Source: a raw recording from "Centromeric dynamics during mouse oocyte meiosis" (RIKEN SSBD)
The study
Confocal time-lapses of mouse oocytes in meiosis, concerning SUMO, PIAS ligases (SUMO ligases), Sgo2 and PP2A at centromeres, and centromeric cohesion.

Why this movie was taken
It is one of several recordings, apparently for one figure, of oocytes expressing dominant-negative PIAS tethered to kinetochores through CENP-C. The linker is a Rec8 fragment, cleavable by its name here and non-cleavable (nc) in the companion set; presumably the two are to be compared. Rec8 is a meiotic cohesin subunit that separase can cut. Left panel: fluorescence, a maximum projection of 10 planes 2.6 µm apart; green is mNeonGreen-PIAS(dn)-Rec8f-CENP-C, magenta is H2B-mCherry (chromosomes). Right panel: transmitted light, middle plane only. 0.119 µm per pixel, field 30 µm; 161 frames about 5.86 min apart, 0 to 937.1 min. The stage at the first frame and any treatment times are not recorded. Whole-field jumps are probably re-centring. The images are smoothed, gamma 0.8, with one fixed contrast per channel for this movie, so a weak channel can show mostly background; bleaching is uncorrected, and one frame is missing (black). The recording was not chosen for what it shows and may be uneventful.

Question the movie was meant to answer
How do the chromosomes behave over time in an oocyte expressing this tethered fusion, and where and when is the green signal seen?

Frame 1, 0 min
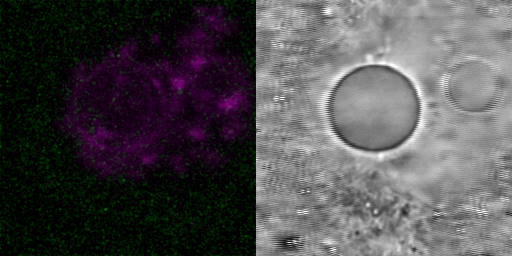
This is a mouse oocyte in prophase I arrest, with its large nucleus, the germinal vesicle, apparently still intact. The smooth sphere about 10 µm across, and the smaller one beside it, are best read as nucleoli. H2B-mCherry shows chromatin wrapped around the larger nucleolus and gathered in patches through the surrounding nucleoplasm and near the smaller one; no individual bivalents have condensed. Granular cytoplasm lies outside.

After meiotic resumption, the germinal vesicle normally breaks down and homologous chromosomes, held as bivalents by Rec8 cohesin, condense and attach to spindle microtubules. At anaphase I, separase cuts Rec8 on chromosome arms so homologues part, while Sgo2 and PP2A keep centromeric Rec8 dephosphorylated and resistant, holding sister chromatids together until meiosis II.

The experiment tethers dominant-negative PIAS to kinetochores through CENP-C, presumably to block SUMO ligation there and test its part in centromeric cohesion. The Rec8 linker should let separase release the PIAS part with its mNeonGreen, perhaps at anaphase I, so loss of kinetochore signal could report cleavage.

For now the fusion forms no kinetochore-like foci above the background speckle. It may be too scarce or not yet made, or dim in this decondensed state; the frame cannot tell which.

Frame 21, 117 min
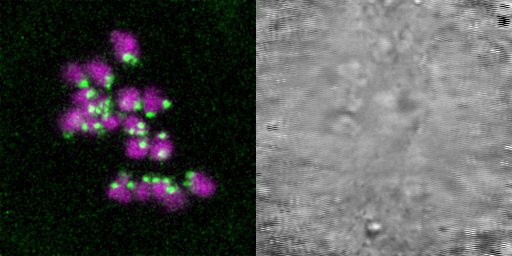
The oocyte has resumed meiosis and entered prometaphase I. The nucleoli and the nuclear boundary are still present at 59 min, with chromatin drawn into coarser strands around both nucleoli; by 64 min both nucleoli are gone and chromatin has collapsed inward, and by 70 min the nuclear outline is lost too, so germinal vesicle breakdown falls within about 10 min. H2B-mCherry has then compacted into bright masses, which resolve by 117 min into separate bodies, probably bivalents. They are scattered rather than aligned; early microtubule forces may be spreading them, but the spindle is unlabelled.

The PIAS(dn) fusion first forms clear foci at 70 min, one frame after the nucleoli vanish, on the chromosomes and often at their edges, as expected for kinetochores of telocentric mouse chromosomes. The foci roughly double in brightness by about 105 min. Many sit in one cluster, perhaps a remnant of centromeres gathered around the large nucleolus. This timing suggests that breakdown gave a cytoplasmic fusion access to centromeres, which then keep loading it; compaction or continuing synthesis could contribute. Persistent foci are consistent with a still uncleaved linker before anaphase.

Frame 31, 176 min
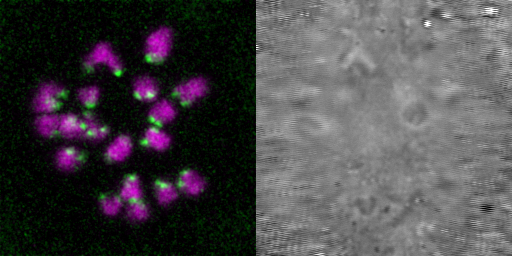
The oocyte is still in prometaphase I, and its chromosomes are now individualising and spreading around a common centre. The crowded centromere cluster loosens gradually, a chromosome-free space opens by about 135 min, and by 176 min the bodies form a rough ring around it, with a group still off to one side. The PIAS(dn) fusion foci mostly face inward. This fits other work on mouse oocytes, where a ball of microtubules carries bivalents to its surface with kinetochores turned toward it; here the microtubules are inferred.

One body opens into a V with a focus at each tip, as expected of a bivalent whose homologues are joined by a chiasma away from the centromeres. With fewer than about 20 separable bodies, this strengthens the bivalent reading: homologues appear linked, so arm cohesion is apparently intact. The foci persist, perhaps somewhat dimmer, which bleaching or depth could explain. Nothing here indicates linker cleavage, and no metaphase plate has formed.

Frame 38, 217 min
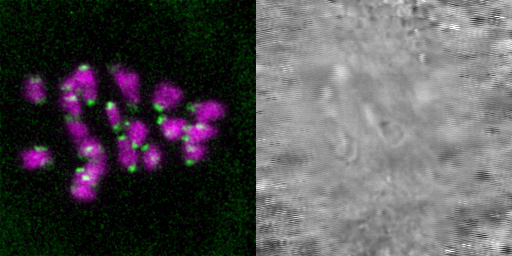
The oocyte is still in prometaphase I, but its chromosome array is being reshaped, probably as the inferred microtubule ball elongates into a bipolar spindle. The open ring persists to about 187 min, then flattens. By 217 min the bivalents occupy a broad band, shorter in one direction (roughly 22 to 16 µm) and somewhat longer in the other, with several in the formerly empty centre. This resembles the prometaphase belt described in other mouse oocytes, though rotation of the array under projection could contribute.

Some bivalents are also changing orientation. The V-shaped one opens from about 205 min into a straighter rod with PIAS(dn) fusion foci near its ends, and by 217 min a few others are elongated across the band with foci at opposite ends. Homologous kinetochores are probably starting to be pulled apart while chiasmata resist; many bivalents remain unaligned. No homologues have visibly separated, so arm cohesion apparently holds, and the persistent foci give no sign of linker cleavage.

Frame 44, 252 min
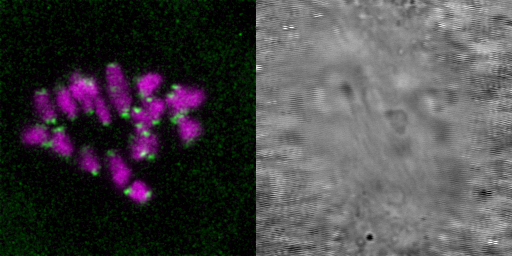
The oocyte is still in prometaphase I, but more of its bivalents appear to be bi-orienting. From about 228 min, several lengthen into near-parallel rods with PIAS(dn) fusion foci at opposite ends, the longest spanning roughly 6 µm. Faint fibrous streaks in transmitted light run in about the same direction through granule-poor cytoplasm, the first direct hint of a spindle axis. Homologous kinetochores are therefore probably being pulled toward opposite poles while chiasmata, locked by arm cohesion, bear the tension.

Congression lags behind. Bivalents keep shifting, and by 252 min they again border an empty centre, in an array still about 21 by 16 µm. A belt around the spindle viewed obliquely could look like this, as could bivalents simply moving outward. One outlying body has its foci oriented across the main axis, so bi-orientation looks incomplete.

No homologues have clearly parted, and the foci persist, giving no sign of separase cutting the Rec8 linker.

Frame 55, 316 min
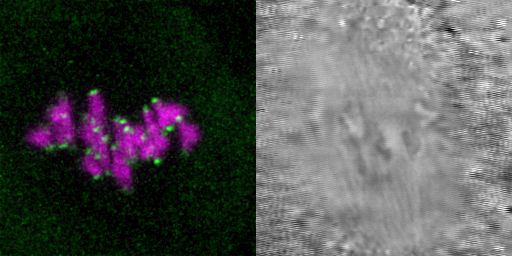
The oocyte is now in late prometaphase I, and its bivalents are congressing toward the spindle equator. Along the spindle axis the array shortens from about 16 to 12 µm, mostly after 293 min, while staying about 21 µm wide; the empty centre has filled. At 264 min one bivalent lies well off toward one pole, but it is no longer isolated by 275 min, so it probably rejoined the others. Fibrous streaks now extend from the chromosomes toward both poles, strengthening the case for a bipolar spindle.

Several bivalents, including two end to end at 275–281 min, are stretched along this axis with PIAS(dn) fusion foci at opposite ends. Opposing pulls, resisted by chiasmata, probably stretch them. Many foci still lie staggered within the band, so alignment is incomplete, though projection through a tilted plate could exaggerate this.

No homologues have clearly separated and the foci persist, so separase cleavage remains undetected. The tethered fusion has not prevented bi-orientation or congression, but without a control, delay cannot be judged.

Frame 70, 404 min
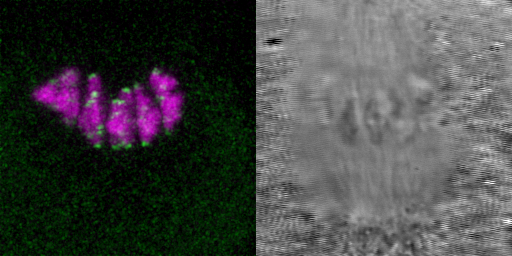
The oocyte is approaching a metaphase I arrangement, although its bivalents settle unevenly. Congression was not a steady continuation of the earlier shortening. The array stays about 12–13 µm deep along the spindle axis through 375 min, with single bivalents lying toward one pole or beyond the plate edge. It then tightens, mostly after 387 min, to about 9 µm in a curved plate about 18 µm wide.

By 404 min most central bivalents lie side by side along the fibrous streaks, with PIAS(dn) fusion foci on the two poleward faces. Homologous kinetochores are therefore probably under balanced opposing pulls, still resisted by chiasmata. The bend could reflect imperfect alignment at the plate edges or the spindle's tilt and rotation under projection, which could also account for some of the thinning.

No two sets of chromosomes move apart, and the foci persist, perhaps fainter by 404 min. Bleaching or depth could cause that, so neither separase activation nor linker cleavage is evident.

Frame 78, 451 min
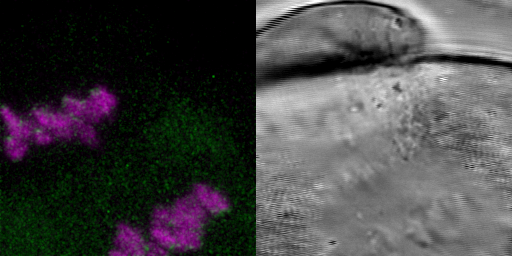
The oocyte has entered anaphase I: its homologous chromosomes separate abruptly between 445 and 451 min. Until then bivalents stay in one plate while the spindle axis turns by roughly 50° and the oocyte surface comes closer, consistent with spindle movement toward the cortex, though rotation of the whole oocyte could contribute. At 445 min the bivalents are still joined along the fibrous streaks; by 451 min two sets lie about 18–19 µm apart on that axis, the inner one partly out of view. Chiasmata have evidently been released, presumably because separase cut arm Rec8.

PIAS(dn) fusion foci have faded slowly since early prometaphase, but now fall faster: they dim by roughly a third already at 445 min, with bivalents still joined, and are faintest at 451 min, mostly on the outer set. Separase cutting the Rec8 linker could do this. However, H2B-mCherry also dims by about a quarter at 451 min, so rapid motion or depth accounts for part of the fall, and this frame alone cannot establish cleavage.

A dome now lies beyond the oocyte surface, but neither chromosome set is in it, so it may be a cortical bulge or something outside; polar-body extrusion is not established.

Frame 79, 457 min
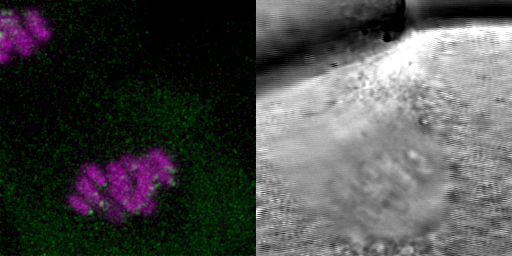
The oocyte is still separating its homologues in anaphase I, now more slowly. The two sets, about 18 µm apart at 451 min, are now at least 21 µm apart, with the outer one partly out of view. Spindle elongation probably contributes. The outer set, previously inside the oocyte outline, now projects beyond it toward the dome, while the surface beneath slopes inward. This favours first polar-body extrusion, with the dome as the forming bulge, but the outline is from one plane and no completed furrow is visible.

Small PIAS(dn) fusion foci are clearer on both sets, several at chromosome edges on the inner one, so a pool remains at kinetochores through homologue separation. They are about half as bright above background as in the last metaphase frames. Partial linker cleavage is plausible, but H2B-mCherry is still dimmer too. In other mouse oocytes, SGOL2 delays cleavage of kinetochore-proximal REC8 until after telophase I (PMC8629431), so Sgo2–PP2A might shield the Rec8 linker here in the same way; intact fusion could also rebind. The frames cannot distinguish these.

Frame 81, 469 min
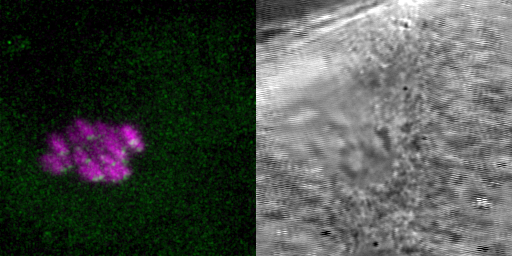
The oocyte is in late anaphase I, and its retained homologue set is staying together as one group. It tightens modestly along the separation axis, from about 9 to 7.5 µm deep, while staying about 12 µm wide; poleward gathering could do this, but so could tilt. The partner set is almost out of view at 463 min and gone by 469 min. Its early shift exceeds that of the inner set, so the two may still be separating, but much of its disappearance reflects field movement.

Fibrous streaks run from the retained set toward the lost one through granule-poor cytoplasm, so spindle microtubules probably still bridge them. No closed furrow is visible, leaving polar-body extrusion unconfirmed.

Several PIAS(dn) fusion foci persist on the retained chromosomes with no clear further decline about 20 min after separation. This supports incomplete removal at anaphase I, consistent with a protected centromeric pool or rebinding. Individual chromatids cannot be resolved, so sister cohesion remains untested.

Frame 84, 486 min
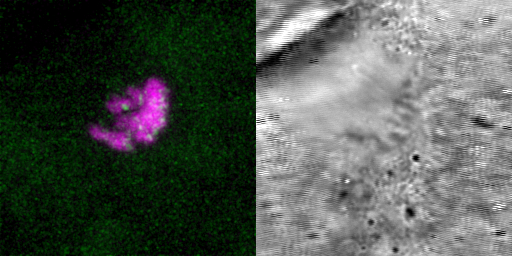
The oocyte appears to be passing from late anaphase I toward telophase I, with its retained homologues still held as one group. From a broad, uneven mass they become, mainly after 474 min, a curved plate about 10 µm across its chord, hollow toward the oocyte surface. By 486 min many PIAS(dn) fusion foci line the convex, inward side. Kinetochores drawn toward the inner pole, with arms trailing toward the midzone, would give this shape. The array also turns, so part of the change could be a more edge-on view.

Faint streaks still cross the granule-poor cytoplasm between these chromosomes and the surface, consistent with persisting spindle microtubules. The partner set remains out of view and no closed furrow is visible, so polar-body extrusion stays unconfirmed.

The foci persist about 35–40 min after separation, strengthening the case that some fusion is retained or rebinds. They show no lasting decline here. Sister chromatids cannot be resolved.

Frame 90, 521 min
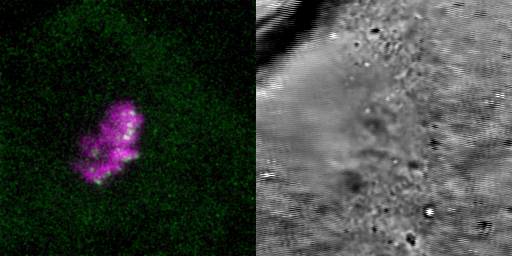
The oocyte is in telophase I or the transition to meiosis II, and its retained chromosomes are gathering into a more compact block. The hollow facing the oocyte surface persists to about 498 min, then fills from 504 min; by 521 min the curved plate has become a straighter mass about 10 by 6 µm. Arms that trailed toward the midzone are probably folding in as pulling relaxes, though rotation under projection could also close the hollow. The mass stays about 13 µm from the surface, and H2B-mCherry shows no nucleus-like decondensation, in keeping with other mouse oocytes, which skip interphase between divisions.

The streaks are less distinct in the granule-poor cytoplasm, which could mean spindle remodelling or just another focal level.

PIAS(dn) fusion foci persist about 70–75 min after separation, mostly on the inward edge, with a few inside the mass. The retained or rebound pool is therefore stable, but paired sister kinetochores cannot be resolved, leaving sister cohesion untested.

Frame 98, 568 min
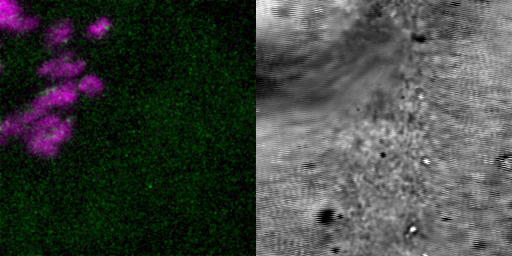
The oocyte appears to have entered prometaphase II: its retained chromosomes have abandoned the telophase block and are individualising. The block is still compact at 527 min, about 12 µm long, but by 539 min it is a loose chain of separate bodies spanning about 18 µm, and by 551 min about 22 µm. They then scatter further, some beyond view, while moving closer to the oocyte surface. Renewed microtubule forces on a remodelling spindle probably spread them; streaks reappear among them at 551 min.

A second H2B-mCherry mass comes into view from 545 min, and at 562 min it overlaps a rounded body against the surface. This supports extrusion of the partner set in a first polar body.

PIAS(dn) fusion foci weaken from about 533 min and are sparse and faint by 568 min, roughly half their telophase brightness above background. In other mouse oocytes REC8 beside kinetochores loses its protection at this transition (PMC8629431), so renewed linker cleavage is possible. It is not required: a companion oocyte with the non-cleavable linker loses its foci at the same stage, which points to bleaching, spreading in depth or release from kinetochores. The wide scatter could mean weakened sister cohesion or simply prometaphase; neither dyads nor single chromatids can be counted.

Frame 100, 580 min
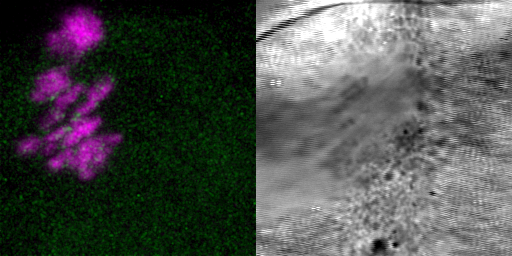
The oocyte is in prometaphase II, and its retained chromosomes are being drawn back together and lined up along a spindle axis. Their long spread shrinks from about 16 to 14 µm, although some bodies were out of view earlier. Several now lie as near-parallel rods, the clearest about 6 µm long, in the same direction as the fibrous streaks. Dark bodies in transmitted light match at least one rod, placing it within this fibre zone. Microtubules are therefore probably orienting the chromosomes on a re-formed spindle, but there is no tight plate yet.

The partner H2B-mCherry mass stays compact nearby, just outside the oocyte's faint cytoplasmic fluorescence, which strengthens the case for a first polar body.

A few faint PIAS(dn) fusion foci can be picked out within the array, but they are hardly brighter than at 568 min, so the loss during prometaphase II has not been reversed and only a small residual pool remains. The rods could be stretched dyads or aligned single chromatids; sister foci cannot be paired, so centromeric cohesion remains unresolved.

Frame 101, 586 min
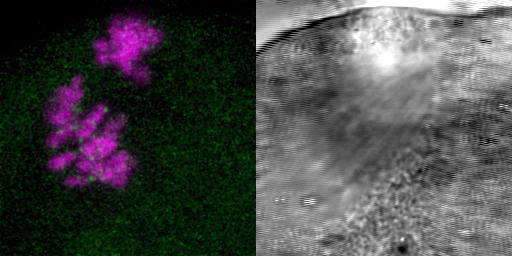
The oocyte is still in prometaphase II, but its retained chromosomes are settling into a more plate-like array. A chromosome that lay out to one side along the spindle axis is now closer to the others, so the group is narrower in that direction (about 14 to 10–11 µm) while remaining about 14 µm long. Several rods lie side by side, parallel to the fibrous streaks, consistent with balanced microtubule pulling. Rotation could contribute to the tighter look, and the alignment is still ragged.

Faint PIAS(dn) fusion foci remain within the array, many between or along rods, so a residual kinetochore pool persists. They cannot be paired into sister kinetochores, so dyads held by centromeric cohesin and aligned single chromatids remain indistinguishable.

The partner homologues look broader and more lobed, and the mass has shifted around the retained set, probably through rotation or a focal change. It now overlaps the edge of the cytoplasmic fluorescence, which weakens the earlier argument from its position outside, though a polar body lying above or below the oocyte edge could project this way.

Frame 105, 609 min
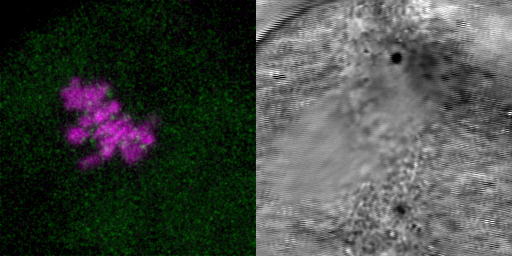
The oocyte stays in late prometaphase II or an early metaphase II-like state, with its retained chromosomes aligned but not stably. Their array tightens to a plate about 13 by 8 µm by 597 min, then becomes knobbier and nearly 10 µm deep, with a few bodies protruding to one side at 603–609 min. Continued adjustment of microtubule attachments could explain this, as could tilt, since the plate also turns by roughly 20°. The fibrous streaks run across the plate until about 603 min, then weaken, probably as another level comes into the middle plane. No two sets separate, so there is no sign of anaphase II.

Faint PIAS(dn) fusion foci persist within the plate. In a metaphase II plate, telocentric dyads would hold their sister kinetochores near the equator, so this fits intact centromeric cohesion, but aligned single chromatids remain possible without resolved pairs.

The partner homologues round up, dim at 603 min and are out of view by 609 min, most likely through a change in depth and field position rather than chromatin loss.

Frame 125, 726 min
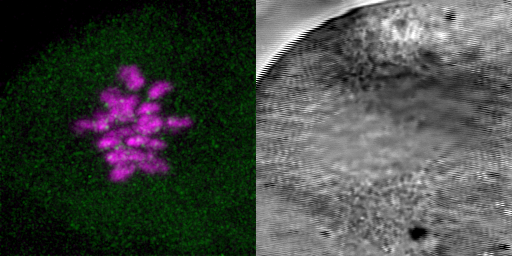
The oocyte is holding in a metaphase II-like state, its chromosomes aligned but in a looser array and without anaphase II. From 627 min the array loosens, and by 650 min it spans about 12 µm along the spindle axis, compared with about 8 µm at its tightest. It then fluctuates and reaches nearly 14 µm by 726 min, with a few rods extending poleward. Mature mouse oocytes normally arrest here through Emi2, which restrains APC/C and thus separase. The streaks and most rods turn together, so the whole spindle probably rotated; tilt could account for part of the apparent spreading.

Faint PIAS(dn) fusion foci remain, clearest at 685–720 min, mostly within the array, at inner rod ends or partway along rods. This favours dyads: sister kinetochores near the equator, with telocentric arms pointing poleward. Centromeric cohesion therefore appears at least partly preserved.

The outlying rods on opposite sides at 726 min could be extended arms or unpaired chromatids; their foci are too faint to tell. The wide array leaves partial cohesion loss possible. Even so, this oocyte rarely shows a body detached from the array, whereas three companions with the non-cleavable linker do so in most frames at this stage, which argues against extensive chromatid separation here.

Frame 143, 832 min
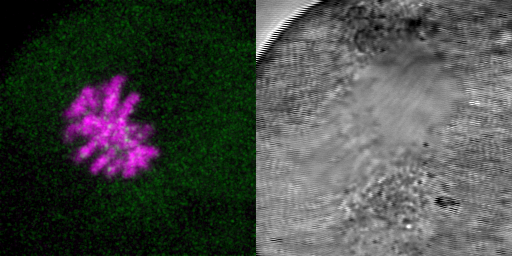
The oocyte is still holding in a metaphase II-like state, consistent with Emi2-dependent arrest, and its chromosomes have been drawn back toward the spindle equator. The opposed outlying rods shift inward by 744 min, and by 761 min the array is a slanted plate about 14 by 9.5 µm. This argues that they were not permanently lost, although tilt could contribute to the tightening. The fibrous streaks and plate turn together by roughly 45°, mostly after 744 min, so the spindle rotates as a unit. By 832 min the array is a rosette about 11–12 µm across, probably a more oblique view of the plate rather than new scattering.

Faint PIAS(dn) fusion foci persist, many in the interior with arms radiating outward. At 797 min a protruding rod carries a focus at its inner end, as expected of a telocentric arm pointing poleward rather than a chromatid pulled out kinetochore-first. This favours largely preserved centromeric cohesion, but sister kinetochores remain unresolved. No two sets separate, so anaphase II has not begun about 380 min after anaphase I.

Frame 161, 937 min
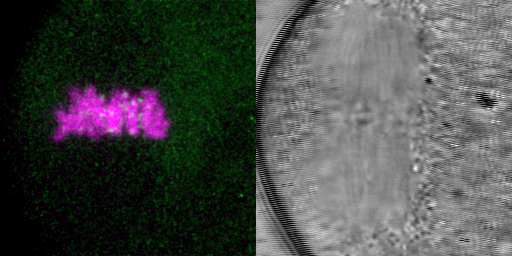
The oocyte ends the recording still in a metaphase II-like state, with its chromosomes pulled into a compact plate. The array loosens first: by 884 min rods protrude toward both poles over about 11 µm. From 890 to 931 min it holds at about 9–10 µm deep, with a few rods still protruding, and only in the last frame reaches about 14 by 6.5 µm. Balanced microtubule pulling keeps the plate aligned, but so abrupt a final narrowing probably owes much to a more edge-on view.

Between 884 and 937 min the rods and plate turn together by roughly 45–65°, leaving a granule-poor spindle about 12 µm wide nearly parallel to the nearby surface. That is the usual placement in mature mouse oocytes, where actin helps hold it, though rolling of the whole oocyte could also produce the turn.

Faint PIAS(dn) fusion foci persist, so a residual kinetochore pool survives. At 884 min a few lie near outer rod tips, which weakens my earlier argument for largely preserved centromeric cohesion. Without resolved sister pairs, some single chromatids remain possible. No sets part about 486 min after anaphase I, consistent with Emi2-dependent arrest.

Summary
A mouse oocyte divides its chromosomes twice from one store of cohesin: separase releases arm Rec8 at anaphase I, while Sgo2–PP2A normally keeps pericentromeric Rec8 until anaphase II. This oocyte begins in prophase arrest, and its germinal vesicle breaks down between 59 and 70 min. Bivalents individualise, form a ring around a chromosome-free centre by 176 min, then stretch along an emerging spindle axis (217–316 min) and align by about 404 min. Homologues part abruptly between 445 and 451 min, so arm cohesion evidently held until then and was released. The retained set gathers into a telophase block by 521 min without visible decondensation, scatters from 539 min and realigns by 580–597 min. The partner set probably enters a first polar body, although no closed furrow is seen. A metaphase II-like array then loosens and tightens repeatedly but never divides through 937 min, consistent with Emi2-dependent arrest. The spindle ends nearly parallel to the surface.

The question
The movie answers the question partly. Chromosome behaviour is clear: alignment (404 min), separation (445–451 min), then realignment without anaphase II (586–937 min). The fusion shows no clear foci at 0 min, forms kinetochore-like foci from 70 min, brightens until about 105–120 min, and marks opposite ends of bivalents at 316 min. It fades slowly through meiosis I, drops by roughly half around anaphase I, stays level to 521 min, weakens again from 533 min and persists faintly at 937 min. Three companions with the non-cleavable linker also lose most of their foci over the recording, so dimming alone does not show cleavage. The step at anaphase I fits partial cleavage better: one non-cleavable oocyte shows none and another a smaller one, but a second cleavable oocyte partly recovers afterwards. In metaphase II this oocyte keeps its chromosomes together, whereas all three non-cleavable oocytes show detached bodies. That fits tethered PIAS(dn) weakening cohesion when it cannot be released, but one cleavable oocyte is scattered too, sister kinetochores are unresolved, and no untethered control was examined.

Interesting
1. Some fusion survives anaphase I (457–521 min), then fades as the oocyte enters meiosis II. In other mouse oocytes SGOL2 delays loss of kinetochore-proximal REC8 until after telophase I (PMC8629431), so the linker may be shielded for the same period, or intact fusion may rebind. Persistence is fairly certain, the cause is not: a non-cleavable oocyte fades at the same stage. Photobleaching kinetochore foci would measure exchange; Sgo2 depletion would test protection.

2. The metaphase II-like array repeatedly loosens and tightens (650–726, 832–937 min), with a few foci near outer rod tips at 884 min. Some sisters may be prematurely separated, or attachments may be adjusting while the spindle tilts. Confidence is low. Chromosome spreads stained for centromeres would count dyads and single chromatids; faster kinetochore tracking with labelled tubulin would separate tilt from movement.

3. The retained chromosomes leave a compact block about 12 µm long and spread over about 22 µm between 527 and 551 min. Spindle reassembly may briefly lose its hold on them, or cohesion may be weakened. Here they regroup, unlike in the non-cleavable companions, where bodies stay detached; counting chromatids in more oocytes of each kind, with catalytically active PIAS as a control, would test whether lasting PIAS inhibition after anaphase I is what matters.

